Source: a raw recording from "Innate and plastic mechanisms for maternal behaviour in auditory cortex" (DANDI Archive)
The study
Pups away from the nest emit ultrasonic distress calls, and virgin females can learn to retrieve them while co-housed with a mother and litter. The authors imaged excitatory or inhibitory neurons in the auditory cortex of female mice during tones, pup calls and tempo-morphed calls, to ask how much call sensitivity is innate and how experience and oxytocin shape it.

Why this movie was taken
It is one of many recordings, here from mouse NV54 (C57BL/6), a virgin female tested for retrieval every 12 hours and imaged 24 h after she first retrieved; the same mouse was also imaged at other stages. Prototypical calls (the most common interval between syllables) were played, but sound times are not stored, so brightening cannot be matched to a call. One grey panel: in vivo two-photon imaging of a calcium indicator (type not recorded) in excitatory neurons; cells brighten as calcium rises with firing. The clip is an excerpt (raw frames 618-851 of 1220), about 0.26 s per frame, 0 to 59.14 s. A 3-frame running mean (0.8 s) and slight smoothing blur fast events. Fixed contrast, gamma 0.7; no motion or bleaching correction. Scale not recorded; orientation may be rotated or mirrored.

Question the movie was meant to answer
Which excitatory neurons, if any, change calcium during a session of prototypical calls, and when?

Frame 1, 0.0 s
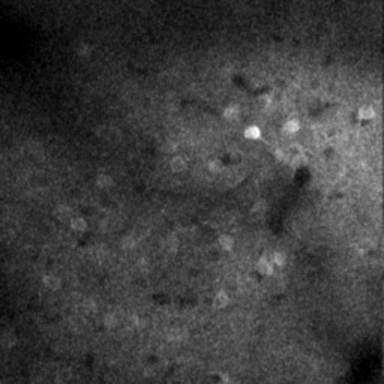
This is a patch of auditory cortex in a living virgin female mouse, imaged 24 h after she first retrieved a pup. Excitatory neurons here receive sound-driven input from the thalamus and from neighbouring cortical cells, while local inhibitory neurons, not the labelled population in this recording, limit when they fire. Spikes open voltage-gated calcium channels, and the indicator brightens as calcium enters, then fades as calcium is pumped out. The fade lasts from a fraction of a second to several seconds, depending on the indicator and the number of spikes; virally expressed GCaMP6s, for example, took about 1.8 s to fall by half in mouse frontal cortex (PMC4177405). The session asks which of these cells are recruited while prototypical pup calls play.

At this moment most of the population looks quiet. Scattered somata barely stand out from the surrounding neuropil, the mesh of dendrites and axons that gives the diffuse glow, and several appear as faint rings, as expected when indicator fills the cytoplasm but is excluded from the nucleus. Unlabelled blood vessels probably make the dark gaps and branching shadows. One soma is far brighter, filled throughout, with a thin process, probably a dendrite, extending from it. It may be firing, but a filled nucleus and steady brightness can also mean heavy indicator expression or poor health. A single frame cannot separate these; a rise and decay would indicate activity, a constant level would not.

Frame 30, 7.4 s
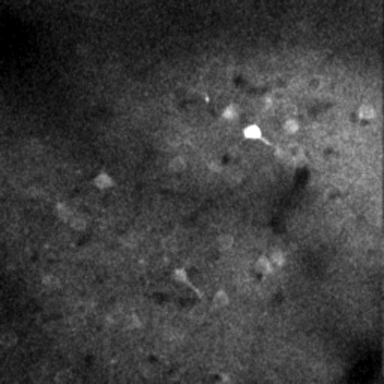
A few excitatory neurons fire in turn while most of the population stays quiet. The bright soma flagged earlier, the strongest responder so far, loses calcium until about 4.9 s, when it is barely brighter than its neighbours, then surges by 6.1 s and lights its process as well. This fall and rise show an active cell and argue against fixed overexpression or poor health, though its filled nucleus remains unexplained.

A nearly invisible neuron on the opposite side of the patch switches on between 2.8 and 3.6 s, its cytoplasm and fine dendrites bright around a darker nucleus, then fades over the next four seconds. So long a tail probably reflects a spike burst, continued firing or a slow indicator.

The strongest responder's neighbour rises first in the later group, from 5.1 s, followed by a dim soma beside the far-side neuron. At 5.9 s a small neuron with a long dendrite, some way from the strongest responder, rises within a frame of that cell's surge. Because other somata nearby hold steady and the tissue is almost still, a focus shift cannot easily explain these rises. Shared input could link the last two, but calls cannot be assigned.

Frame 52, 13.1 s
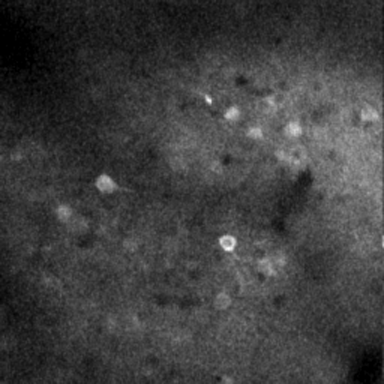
Firing moves on to other excitatory neurons while the strongest responder recovers. After its 6 s surge, that soma stays saturated to about 7.7 s, then dims steadily until it matches its neighbours by 13.1 s, as expected if spiking falls and calcium is pumped out. No dark nucleus appears as it dims, so display saturation alone does not explain its filled look.

The neuron on the far side of the patch and the dim soma beside it brighten together at about 9 s; the former fades by 11.3 s and rises again by 13.1 s. One of the paired somata at the far end of the vessel-like shadow peaks at 10.0 s with its dendrite lit, and the strongest responder's neighbour peaks half a second later. A ring-shaped cell rises slightly at 9.2 s, settles, then lights strongly between 12.8 and 13.1 s, its cytoplasm around a dark nucleus.

Thin processes also flash, some without a visible soma, probably dendrites whose cell bodies lie outside the focal plane. The tissue shifts slightly near 8.4 and 13 s, which could add to these brief flashes, but hardly to the strong ring while nearby cells hold steady. The staggered timing argues against one population-wide response; calls remain unassignable.

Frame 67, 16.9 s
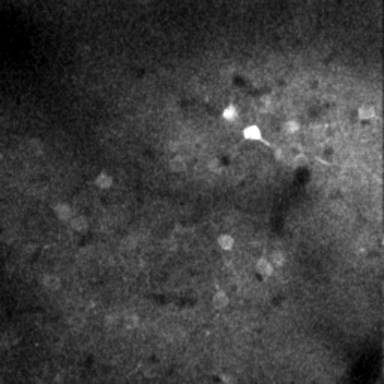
Firing passes from one pair of excitatory neurons to another. The ring-shaped cell and the neuron on the far side of the patch both peak near 13.8 s, then fade together through 16.9 s. As they decline, the strongest responder's neighbour rises from 14.3 s and stays bright for over two seconds, suggesting continued spiking or slow indicator decay. The strongest responder itself, weak until 15.6 s, rises by 16.4 s and surges by 16.9 s. Its dendrite lights too, probably from spikes spreading back into it; an aligned segment farther along may be the same branch re-entering the focal plane.

The ring cell's nucleus fills in as its response peaks and stays filled while the cell dims, so display saturation cannot be the whole cause. Calcium may be reaching indicator inside the nucleus with a delay, though a small focus shift is possible. My earlier suggestion that a filled nucleus may mean poor health therefore weakens. Paired timing fits shared input, but could be chance.

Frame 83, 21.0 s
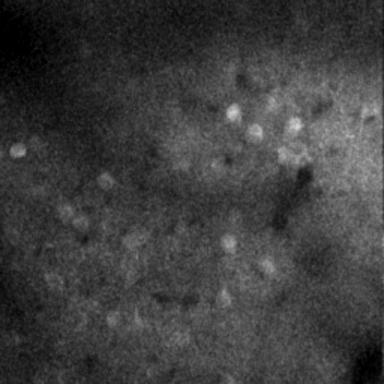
The strongest responder finishes its response and recovers. Its soma stays near maximum from 16.9 to about 18.2 s, then dims to its neighbours' level by 21.0 s, a decay of about three seconds that fits falling spiking, calcium extrusion and indicator kinetics. Its neighbour declines earlier, mostly by 18.9 s, so the two responses overlap without being locked together. The attached dendrite fades with the soma, but the aligned segment farther along is gone by 17.7 s while the soma is still bright. It may be a thin branch clearing calcium faster, or a different process. Other fine processes flash at 17.7–18.2 s, probably from neurons outside the plane.

At 21.0 s a soma on the far side, near the edge of the patch, becomes bright after being invisible at 20.2 s. It may have begun firing, but the tissue also shifts here and several cells change outline, so it could have moved into focus. The same caution applies to the clearer ring-shaped cells beside the vessel-like shadow.

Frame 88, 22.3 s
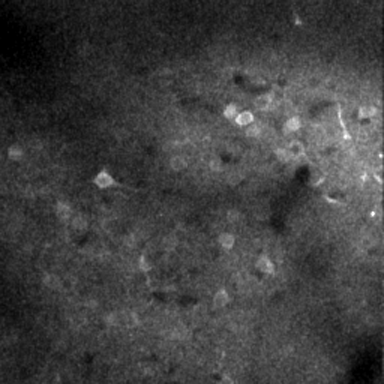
Several excitatory neurons appear to become active almost together, though tissue movement complicates the reading. The far-side neuron, already a dim ring, brightens from 21.5 to 22.0 s and lights its dendrite, as expected if spikes raise calcium through its cell body and spread back into its branches. A different ring-shaped cell, wedged between the strongest responder and its neighbour and hardly visible before, emerges at 21.8-22.3 s with a dark nucleus. The ring-shaped cell that peaked with the far-side neuron near 13.6 s lies elsewhere and stays dim here, so that pairing is not repeated. Shared input to the two cells rising now is possible, but coincidence or a common change of focus is equally so.

Fine processes beyond the vessel-like shadow and a small structure at the patch margin also brighten. Vessel outlines change and previously filled somata soften, so the imaging plane is probably shifting back and revealing some of these structures.

The edge soma that appeared at 21.0 s peaks at about 21.2 s and has lost roughly 40% of its gain by 22.3 s. That pace fits calcium recovery, so it probably fired, although movement may have helped reveal it.

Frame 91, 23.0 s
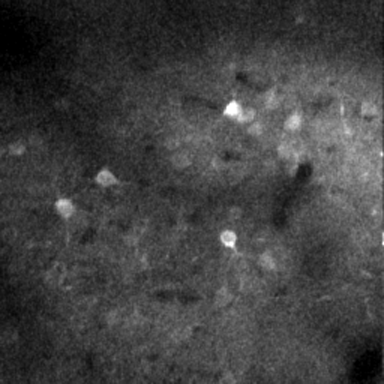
Calcium rises in three further excitatory neurons as the tissue moves again. The strongest responder's neighbour, touching the newly seen ring, brightens from 22.5 s and is near maximum by 22.8 s. The dim soma beside the far-side neuron rises over the same period and shows a thin process by 23.0 s. The third is the ring-shaped cell that peaked near 13.6 s, on the near side of the vessel-like shadow. It rises slightly at 22.8 s, then strongly by 23.0 s, its cytoplasm bright around a darker nucleus and a short dendrite lit. All three gains far exceed any change in steady somata nearby, so they probably reflect spiking, though the tissue shift is near its greatest at 23.0 s and may contribute. Their near-coincidence could come from shared input.

The newly seen ring dims only modestly, its outline blurring against its brightening neighbour, a pace that falling calcium could produce. Fine processes beyond the vessel-like shadow vanish and probably left the focal plane. The far-side neuron holds nearly steady.

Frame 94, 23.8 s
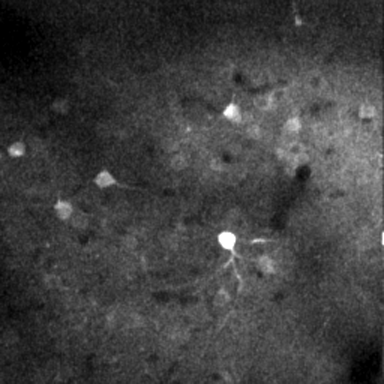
The neuron on the near side of the vessel-like shadow continues into the strongest response of this interval, probably driven by a burst of spikes. At 23.3 s its cytoplasm nears maximum around a slightly dimmer nucleus, and a long dendrite is already lit far from the soma. By 23.6 s the whole soma is saturated, so nuclear calcium can no longer be judged, and by 23.8 s a second branch shows clearly. Spikes spreading back from the soma would raise calcium across the tree like this, though synaptic input may add to it. A separate short segment nearby brightens on the same schedule. It may be another branch of this cell, linked out of plane, or a process from a different neuron.

The soma at the far-side patch edge brightens steadily from 23.0 s and shows a thin process by 23.8 s, a second rise that fits renewed spiking. The dim soma beside the far-side neuron loses its lower process. The tissue is shifting back over this interval, so focus may help with both, but hardly explains the near-side surge, which dwarfs any change in steady somata.

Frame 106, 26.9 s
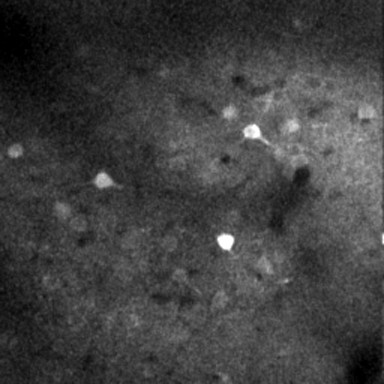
The near-side neuron still holds high calcium in its soma while its visible dendrites dim, and the strongest responder fires again. The near-side soma stays saturated through 26.9 s, so any decline there is hidden, but its branches fade by 24.8 s. Thin dendrites have more membrane per volume and can clear calcium faster. Focus may contribute, because different short segments appear beside and beyond the soma at 25.3 s as other processes vanish.

The far-side neuron brightens strongly between 24.6 and 25.3 s and regains its process, and the edge soma rises with it. The tissue moves little then, so both probably fired, and shared input could explain the timing. The dim soma beside the far-side neuron fades, as does the strongest responder's neighbour over about two seconds, consistent with calcium recovery.

The strongest responder, barely visible by 26.1 s, starts to rise at 26.4 s and is bright by 26.9 s, its cytoplasm surrounding a slightly darker nucleus and its dendrite lit. Neighbouring somata and the tissue hold nearly steady, favouring a spike burst. It fired at about 6 and 16.3 s too, so its bursts have come roughly ten seconds apart.

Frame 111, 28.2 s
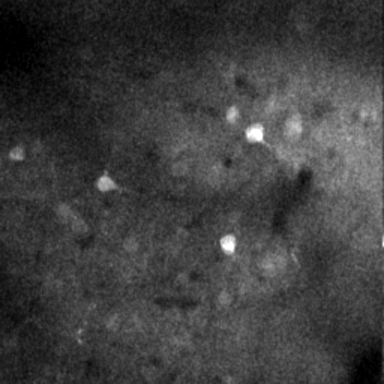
The strongest responder completes its calcium rise, and a distant neuron fires weakly with it. Its soma saturates by 27.1 s, hiding the nucleus, while its main dendrite brightens and a thin second process appears on the opposite side. This fits a spike burst spreading from the soma into several branches, although dendritic input could add calcium. The small neuron with a long dendrite that rose alongside it at 5.9 s rises again, modestly, by 27.1-27.4 s, while the tissue is still. A repeated pairing makes shared input more plausible.

The strongest responder's second process fades by 27.9 s and its main dendrite is faint by 28.2 s, while the soma remains very bright. As in the near-side neuron, thin branches may clear calcium sooner than the soma. The near-side neuron finally drops below saturation at 27.9-28.2 s, about four seconds after reaching it, suggesting that calcium is beginning to fall.

Movement weakens both readings: from 27.6 s vessel outlines soften, somata change shape, and the far-side neuron gains an upper process without brightening. The fading dendrites may therefore be partly leaving focus.

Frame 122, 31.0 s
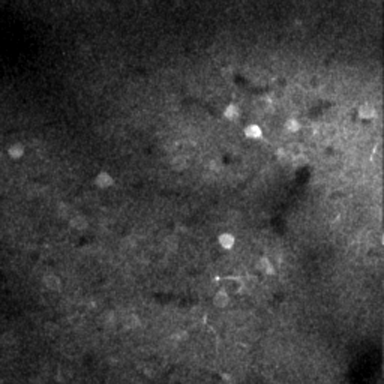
The earlier responders recover while calcium rises in fine processes belonging to neurons that cannot be identified. The near-side neuron is saturated again at 28.7 s, so its dip at 28.2 s was probably movement. Its real decline begins after about 29.2 s and continues smoothly to 31.0 s. The strongest responder dims until about 29.7 s, then holds level through 31.0 s, so some spiking probably continues. The far-side neuron fades steadily and loses its processes, as expected if spiking falls and calcium is pumped out. The soma at the far-side patch edge brightens to a peak at about 29 s and then fades over two seconds; that decay outlasts the movement, so it probably fired too.

The strongest responder's dendrite is clear again at 29.2-30.5 s, so its earlier fading was at least partly a focus change. The ring-shaped cells near the vessel-like shadow that sharpen at 29.2-29.7 s probably shifted into focus too.

A process beyond the near-side soma appears at 30.2-30.5 s and is strong by 31.0 s, ending in a bright spot, perhaps a branch turning out of plane. Other segments light at 31.0 s. Somata and vessels barely change, favouring dendritic calcium over movement.

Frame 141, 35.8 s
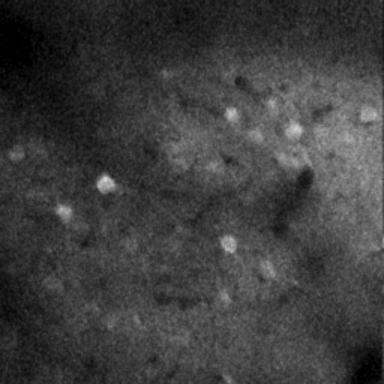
Activity shifts back to the far side of the patch as earlier responders recover. The soma beside the far-side neuron, nearly invisible again by 32.3 s, switches on between 32.5 and 33.3 s, with calcium high in its soma and in several fine dendrites radiating from it, and peaks at 33.8 s. The far-side neuron itself, dim since 31 s, starts to recover at 32.3-32.8 s and is clearly brighter by 34.0 s. A small tissue shift near 32.5 s may help at first, but both cells keep rising after it passes, favouring spiking. The near-coincidence could reflect shared input, but two cells are weak evidence. The first cell's dendrites vanish by 35.8 s as the tissue shifts and softens, so clearance and lost focus cannot be separated.

The strongest responder, still high at 31.2 s, dims smoothly to near its surroundings by 35.8 s, about nine seconds after its burst began, suggesting spiking tapered off rather than stopped abruptly. The near-side neuron dims until about 35.3 s; its rebound at 35.8 s may be movement. The process beyond it peaks near 31.5 s and loses more than half its signal by 32.0 s, before the shift, supporting a brief dendritic calcium rise.

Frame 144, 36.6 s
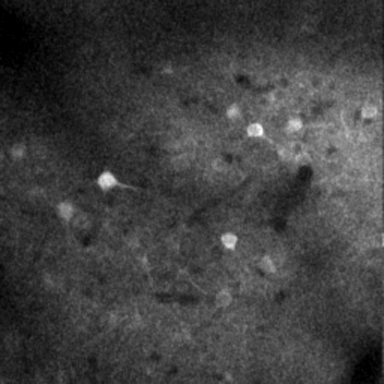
The strongest responder probably fires a fresh spike burst, about ten seconds after its last. Its soma is dim through 36.1 s, rises modestly at 36.4 s and is near maximum by 36.6 s, with cytoplasm bright around a slightly darker nucleus. A nucleus that looks dim as the burst begins suggests that this cell's filled look develops later in each response. The dendrite pointing toward the ring-shaped cells by the vessel-like shadow lights with it, as expected if spikes spread back from the soma and open calcium channels along the branch. Its two bright neighbours hold steady or dim slightly, so focus alone hardly explains the rise.

The tissue does shift, however: vessel edges sharpen, fine processes appear and a filled soma becomes a ring. The far-side neuron and the near-side neuron both brighten from 35.8 s to about 36.4 s, and the former's process returns, clear by 36.6 s. That could be renewed spiking, but refocusing is at least as likely, which suggests that lost focus contributed to vanishing dendrites at 35.8 s. Only one neuron is convincingly recruited here, so firing remains sparse.

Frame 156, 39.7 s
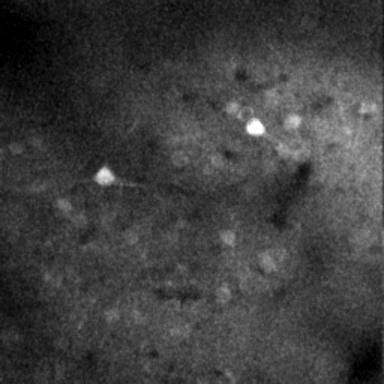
The strongest responder continues into a strong response, probably a sustained spike burst, and its occasional partner fires with it. The strongest responder's soma saturates by 37.1 s and stays so through 39.7 s, hiding both nuclear calcium and any early decline. Its dendrite is brightest between 37.1 and 38.1 s, when a faint process also appears on the opposite side, then fades while the soma stays saturated; thin branches again seem to clear calcium before the soma.

The small neuron with a long dendrite, which rose with this cell near 6 and 27 s, lights from 36.6 s, peaks at 37.1 s and is mostly gone by 39 s. A third joint response strengthens the case for shared input, though two cells could also be linked through others. The near-side neuron dims over three seconds, as expected during recovery.

The far-side neuron dims until about 38 s, then climbs steadily to 39.7 s and shows a second process. The tissue shifts back and forth over this time while the climb does not reverse, so renewed firing is likely. A ring-shaped cell that emerges beside the saturated soma as the tissue moves at 39.7 s is more probably refocusing.

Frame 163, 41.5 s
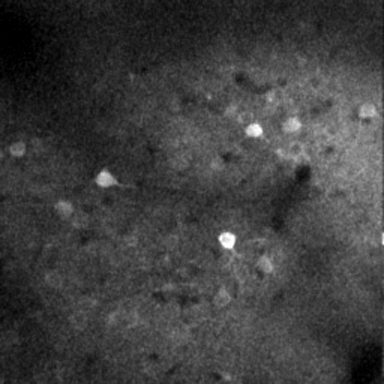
The near-side neuron fires a probable spike burst as the strongest responder starts to recover. The near-side soma is dim at 39.7 s and rises through 40.5 s, with calcium high in the cytoplasm around a darker nucleus and a short dendrite lighting at its base. After a slight pause it strengthens to near maximum by 41.5 s. Having dimmed over the previous interval, it is being re-recruited. Most other somata show no comparable gain, so refocusing cannot easily account for the rise.

The strongest responder falls below saturation by 41.5 s, about four seconds after reaching it, and its dendrite is almost gone. Spiking has probably tapered off, though rings sharpening elsewhere show that focus is shifting too.

A thin process beyond the shadow is visible from 39.9 to 40.5 s and gone by 41.0 s, either a brief dendritic calcium rise or a branch crossing the focal plane. A structure at the patch margin also brightens from about 40.2 s, but it is too cut off to identify.

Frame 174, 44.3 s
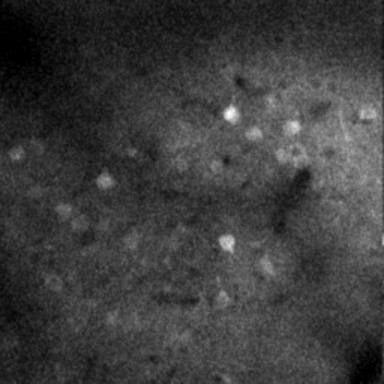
Two excitatory neurons fire probable spike bursts about a second apart. The near-side neuron reaches saturation by 42.0 s, and calcium rises through its branching dendrites and a separate segment that also lit during its burst at 23.6 s, probably another of its branches. A bright spot and further segments on its other side flash by 42.0-42.5 s and fade by 43.8 s. These flashed near 8.5 s, when the near-side neuron was only weakly active, and stayed dark during its 23.6 s burst, so they more likely belong to another neuron. The near-side soma dims more slowly, but is clearly recovering by 44.3 s.

The strongest responder's neighbour, dim since about 39 s, rises from 42.0 s and is near maximum by 43.0 s. A long dendrite and distant fragments light with it, then mostly fade by 43.8 s while the soma stays bright. The strongest responder beside it keeps dimming, so a shared focus change hardly explains the rise. The soma at the far-side patch edge also brightens, peaking near 42.6 s.

The far-side neuron dims and loses its process. Tissue softening from 43.8 s may exaggerate the late losses, and the ring-shaped cells re-emerging at 44.3 s probably reflect refocusing.

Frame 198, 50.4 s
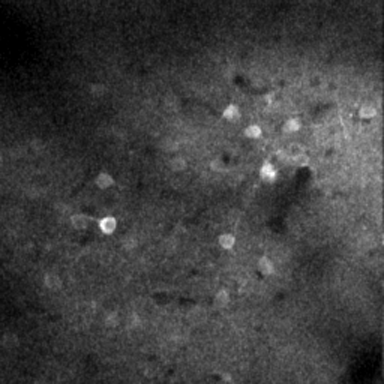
Firing passes among several excitatory neurons, ending with two near-simultaneous rises. The near-side neuron, recovering at 44.3 s, brightens again by 45.1 s around a darker nucleus, then dims through 49.4 s. Renewed spikes are possible, but sharper tissue may contribute. The strongest responder's neighbour loses most of its remaining signal by 45.6 s.

The strongest responder fires again: its soma rises between 46.6 and 48.1 s, again about ten seconds after its last burst, with its dendrite toward the ring-shaped cells. The small neuron with a long dendrite shows only a trace of a rise at 47.4 s. This burst is weaker and barely saturates, and the tissue is still, so its timing is more trustworthy: the dendrite loses half its gain by 48.6 s, the soma not until 49.4 s. This supports faster calcium clearance in the branch.

A soma between those rings and the shadow emerges faintly at 49.4 s and is strong by 50.4 s. A neuron on the far side, below the two seen earlier there, is invisible at 49.4 s and near maximum at 50.4 s, calcium high around its darker nucleus and in a process reaching toward a neighbour. Small tissue movement may help reveal both, but nearby somata change far less, favouring spiking. Shared input is possible.

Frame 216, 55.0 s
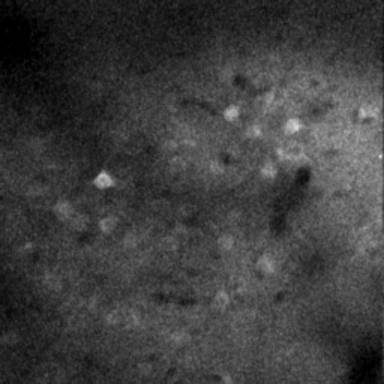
Firing passes from the newly active far-side cell to the strongest responder's neighbour, then back to the first far-side neuron. The neighbour, already moderately bright at 50.4 s, approaches saturation by 51.2 s with dendrites lit on opposite sides, probably a spike burst spreading back into its branches. The dendrites are mostly gone by 52.0 s, while the soma dims slowly through 55.0 s. Its close neighbours do not rise with it, so focus alone hardly explains this.

The far-side cell and the soma beside the vessel-like shadow, which rose almost together, now recover at a similar pace: each keeps about half its gain at 53 s and a fifth to a quarter at 54.8 s. In the far-side cell the nucleus fills over about three seconds as its cytoplasm dims, consistent with delayed nuclear calcium or indicator response, though a focus shift remains possible.

The soma beside the far-side neuron rises modestly between 51.2 and 52.5 s. The far-side neuron itself holds steady until 53.8 s, then brightens to a plateau by 54.5-55.0 s with a thin process. Because most other cells are dimming, renewed spiking is likely. Slight tissue softening may exaggerate the final losses elsewhere.

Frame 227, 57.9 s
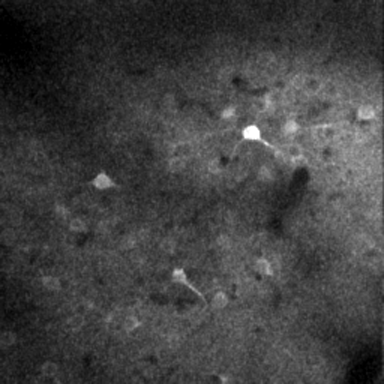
The strongest responder and its distant partner begin probable spike bursts at the end of this interval. The strongest responder fades until about 56.8 s, then rises by 57.3 s and saturates by 57.9 s. Its dendrite toward the ring-shaped cells lights again, with a thinner branch opposite, as expected from back-propagating spikes. Its bright neighbours do not rise with it, so refocusing hardly explains the surge. This is its sixth burst in the recording, and each has followed the last by roughly ten seconds.

The small neuron with a long curved dendrite, barely visible at 57.3 s, is bright at 57.9 s. It also rose with the strongest responder near 6, 27 and 37 s, so the two probably share an input or belong to one linked group. The tissue barely moves here, so focus is an unlikely cause.

The far-side neuron starts to recover, with a small rebound at 57.6 s; its nucleus fills as its cytoplasm dims, again consistent with delayed nuclear calcium or a focus shift. Processes at the patch margins flash around 56.1-56.3 s and vanish by 56.8 s, either brief dendritic calcium or movement.

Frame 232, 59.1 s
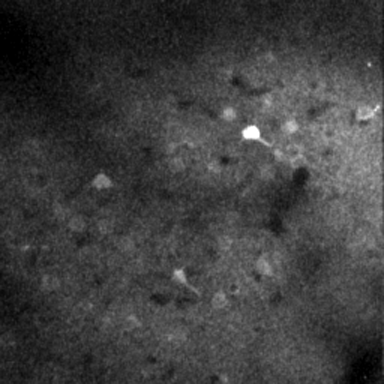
The strongest responder still holds high calcium in its soma, while its branches begin to lose theirs. The soma stays saturated through 59.1 s, hiding any decline, but the thin branch on its opposite side is gone by about 58.6 s and the dendrite toward the ring-shaped cells dims and shortens. Its partner, the small neuron with a curved dendrite, peaks at 58.4 s, then dims and loses the far end of its dendrite, so its burst was probably brief. The tissue moves little, which favours falling calcium over lost focus, and faster clearance in thin branches fits the strongest responder's earlier bursts.

Near the patch margin, a process curving past a moderately bright soma lights from 58.4 s and stays bright, along with a separate spot. The soma itself does not rise, so these are probably dendrites of another neuron, either active or moving into focus. The far-side neuron keeps recovering.

The excerpt ends with firing still sparse and mostly staggered, apart from this one pair; its relation to calls remains unknown.

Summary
In this patch of auditory cortex, spikes open calcium channels in excitatory neurons. Calcium rises in the soma and often the dendrites, then takes seconds to clear. Most neurons stay quiet while about a dozen fire, several of them repeatedly.

The strongest responder, already bright at 0 s, surges six times, at about 6, 16.3, 26.6, 36.5, 47 and 57.3 s. A small neuron with a long dendrite, well away from it, rises within a frame or two at 6, 27, 37 and 57.6 s, only faintly at 47 s, and not at 16 s. Other cells follow their own timing. The strongest responder's neighbour has clear peaks near 10.5, 23, 43 and 51 s, among others. The near-side neuron fires strongly near 13.6, 23 and 42 s. The far-side neuron rises about ten times, and the soma beside it fires near 9, 23 and 34 s. A few cells, such as the pair at 50 s, respond once. Repeated tissue shifts, most between 20 and 41 s, make several faint or brief rises uncertain.

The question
Partly answered. A small set of excitatory neurons clearly changes calcium, at the times above. Rises that lit a soma and its dendrites while neighbours held steady are the most secure. The strongest responder's surges do not consistently coincide with tissue movement, so movement does not explain them. Whether calls drove any of these responses cannot be judged without sound times, and one session cannot show an effect of maternal experience.

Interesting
1. The strongest responder surges every 9.9 to 10.6 s (mean 10.3 s), and a distant neuron joins most surges. This could reflect locking to a regularly repeated sound, or an internal or arousal rhythm. The brightest cells in five other recordings of this dataset, two of them from this mouse, show no comparable ten-second pattern. I am confident of the spacing and the pairing, not of the cause. Test: extract both traces across all 1220 frames, align them to recovered stimulus logs, and compare with silent sessions.

2. The strongest responder's dendrite dims before its soma, probably because thin branches clear calcium faster. The best case is the 47 s burst, hardly saturated and with still tissue: the dendrite lost half its gain 0.8 s before the soma. The small neuron's dendrite did not fade before its soma near 7 s, so the rule is not general. Confidence is moderate. Test: unsaturated, motion-corrected volumetric imaging with a calcium-insensitive reference label.

3. Nuclei look dark as several responses begin and fill as the cytoplasm dims. This includes the strongest responder, whose filled look is therefore not proof of poor health. In the far-side cell of 50 s, nuclear signal rose from about two thirds of the cytoplasmic level to equal it in three seconds. Some indicator may lie inside these nuclei and report calcium slowly; in cultured hippocampal neurons the nuclear envelope itself caused no measurable delay (PMC1950097). Virally expressed GCaMP6 can also accumulate in nuclei, a sign of cell stress (PMC4177405). Confidence is low, because focus and light from above and below the nucleus could contribute. Test: z-stacks with a nuclear marker, and a nucleus-targeted indicator.

